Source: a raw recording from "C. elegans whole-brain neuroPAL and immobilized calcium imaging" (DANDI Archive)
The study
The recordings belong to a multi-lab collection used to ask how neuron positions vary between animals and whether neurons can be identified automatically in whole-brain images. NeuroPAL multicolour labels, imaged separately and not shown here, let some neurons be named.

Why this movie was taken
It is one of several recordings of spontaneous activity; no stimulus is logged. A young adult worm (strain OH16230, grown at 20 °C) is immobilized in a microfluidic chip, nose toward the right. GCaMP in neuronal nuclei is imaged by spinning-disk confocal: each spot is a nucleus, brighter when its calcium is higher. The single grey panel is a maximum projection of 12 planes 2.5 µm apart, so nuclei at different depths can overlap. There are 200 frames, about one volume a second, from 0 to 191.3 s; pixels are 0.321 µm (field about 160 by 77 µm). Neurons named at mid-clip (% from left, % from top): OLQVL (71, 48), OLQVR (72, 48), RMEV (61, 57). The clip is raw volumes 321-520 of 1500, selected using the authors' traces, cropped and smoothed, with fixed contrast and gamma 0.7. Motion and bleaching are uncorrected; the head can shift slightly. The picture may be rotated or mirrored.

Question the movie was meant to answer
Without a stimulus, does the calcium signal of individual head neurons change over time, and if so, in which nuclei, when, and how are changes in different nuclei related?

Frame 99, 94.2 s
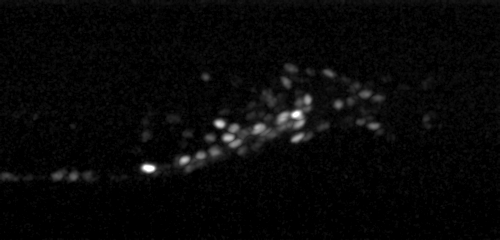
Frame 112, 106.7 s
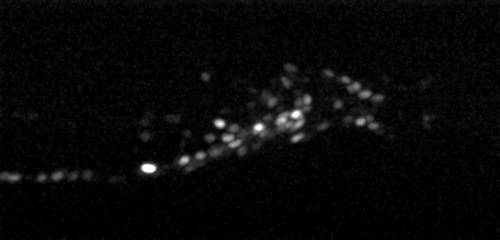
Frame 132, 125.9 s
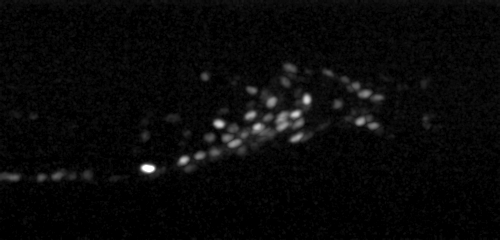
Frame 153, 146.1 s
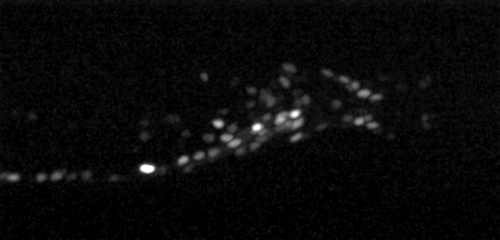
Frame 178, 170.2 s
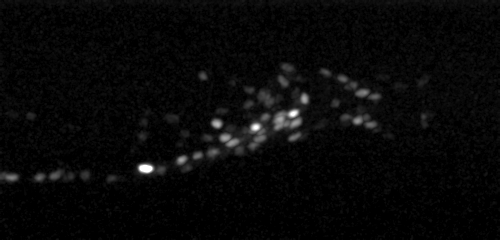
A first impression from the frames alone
A failed return holds the network in an intermediate state, with different cells returning by different amounts. Seen: at about 125-131 s the formerly silenced mid-cluster nucleus regains full brightness, while RMEV, the isolated nucleus and the middle dorsal-row nucleus return only partly, and the fast riser and slow mid-cluster nucleus dim but stay visible. The former leading cord cell is not clearly restored. By 136-141 s the reverse-like set dominates again. This is not an all-or-none switch of one variable: some neurons appear to have a low threshold for the old state and others need a full commitment. Inference: it could be a subthreshold attempt to leave the state, or a distinct third state.

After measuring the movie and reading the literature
A brief, cut-short switch between two brain states
In an unstimulated worm the brain began to leave one activity state and fell back after about 8 seconds, with different neurons returning by very different amounts; this movie cannot show why, but in one other worm normal differences in how fast neurons rise account for most of such an effect, and in a second they account for the order but not the size.

About 35 seconds after this worm's head neurons switched from a forward-like to a reverse-like pattern, the pattern began to undo itself and then re-formed. The state names are my inference from RMEV and from named cells in other movies; no behaviour was recorded. The first reader's description holds up. Of 11 forward-set nuclei, 2 returned fully, 7 partly (RMEV 0.48, the isolated nucleus only 0.14) and 2 cord nuclei not at all, while 10 of 10 reverse-set nuclei dipped by 0.45-0.87. Stable registration, steady background and opposite changes in neighbours rule out drift or focus for the event as a whole. Saturation hides the brightest cord cell's dip, which its rim shows.

Why the returns differ cannot be tested in this clip: it contains no complete return. The only model I could train on it predicted returns that were too large. The reader suggested thresholds or a third state. The simpler idea is that the return lasted only about eight seconds, so slow cells were caught part-way. I tested it in other animals by comparing each cell's partial return with the same cell, at the same delay, in a complete transition.

In movie 642 the idea passes: 10 of 14 forward-set cells agree within 0.2 and rank order is close (rho 0.90). In 643 it passes for order (rho 0.74 and 0.63) but not for size: 8 of 13 and 9 of 12 cells fall short and none exceeds. In 636 only 4 cells qualify, and size does not match the early transition. Falling cells give weak agreement everywhere. In the main movie, cells that lost signal faster also returned more (rho -0.63, n=11), which is modest support. So rise speed is a real part of the story, a weaker drive in some events is probably another, and thresholds remain possible for a few cells. I put the timing explanation at 60%.

A third plateau state is not supported in the main movie, where everything rises and falls, but path geometry in 643 does not exclude it. Three cells active around the event could be turn neurons (turns often follow reversals, PMC8570696), but they are unnamed.

Cut-short excursions occur in 3 of 3 other clips, all chosen for large shared changes. One-volume-a-second sampling, maximum projection and short excerpts cannot create the event, but overlap and clipping can bias single cells' fractions, and excerpting is why a complete return is missing. The nearest paper I opened, PMC6624016, already describes stereotyped cycling with branch points; only the per-cell accounting is new. The source paper could not be opened.

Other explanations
1. Weaker drive or cell-specific commitment thresholds. For: the shortfall in 643 (8 of 13 and 9 of 12 lower, none higher); over-prediction in the main movie; 2 of 11 main-movie cells do not return. Few cells look threshold-like, rising over 0.3 in a complete transition but under 0.1 in the cut-short one: 0 of 14 in 642; 1 of 13 and 2 of 12 in 643, with (306,170) in both. Against: 642 needs no threshold. A uniformly weaker drive and true thresholds are not separated. About 30% as main cause, thresholds proper about 12%.

2. A distinct third state. For: (251,90) and (270,101) are active mainly here; in 643 the event lies no closer to the complete path than to a straight line, 0.38-0.50 against 0.36-0.46 and 0.22-0.32 against 0.18-0.30. Against: no plateau in the main movie, and 642 stays closer to the complete path (0.17-0.25 against 0.21-0.33). An ordinary turn phase after reversal would fit too, but those cells are unnamed. About 8%.

3. Artefact. Opposite changes in neighbours, stable registration and background argue against it for the event. Projection overlap, saturation and cord drift can bias individual fractions. About 2% for the event as a whole.

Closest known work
Nearest opened: PMC6624016 (passages only): immobilized whole-brain recordings form stereotyped loops; loop identity and phase predict later activity, and where loops pass near each other the future is stochastic. Same: spontaneous cycling along repeatable paths in immobilized worms, with branch points. What is left as new: only the per-cell list of returns in cut-short excursions and their comparison with complete transitions, and that comparison passes fully in just one animal.

PMC8570696 (opened, passages): AIB/AVA/RIM active in reversals, AIY/RIB/AVB in forward runs, AIB/RIB/RIV in turns that typically follow reversals. Different: AVA scored ON/OFF; no per-cell partial returns in the passages read.

PMC12768384 (opened, passages): model of partly synchronised, graded premotor neurons switching between high and low. Different: no cut-short events in the passages read.

PMC13661047 (opened, passages): AVA, RME, SMDD and SMDV clusters. Different: nothing on cut-short transitions in the passages read.

PMC7862714 (abstract only): control model of switching with fast and slow timescales.

Kato et al. 2015 was not opened; from memory it is the likely prior description of graded, stereotyped transitions.

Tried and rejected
Symmetric one-driver filter: failed on the main movie. First saturation check used the wrong window, redone in a check. Path geometry against the straight line: favours the known path in 642, does not in 643. Falling cells: not significant in 642 or 643, and 643 null windows reach 0.57, above the event's own 0.31. Main reverse-set entry against re-entry lag: not significant. 636 matched-delay test: only 4 forward-set cells pass the signal threshold, and their size does not match the early complete transition. The earlier claim that 'most of that difference' is explained in two worms is withdrawn: it holds in one.

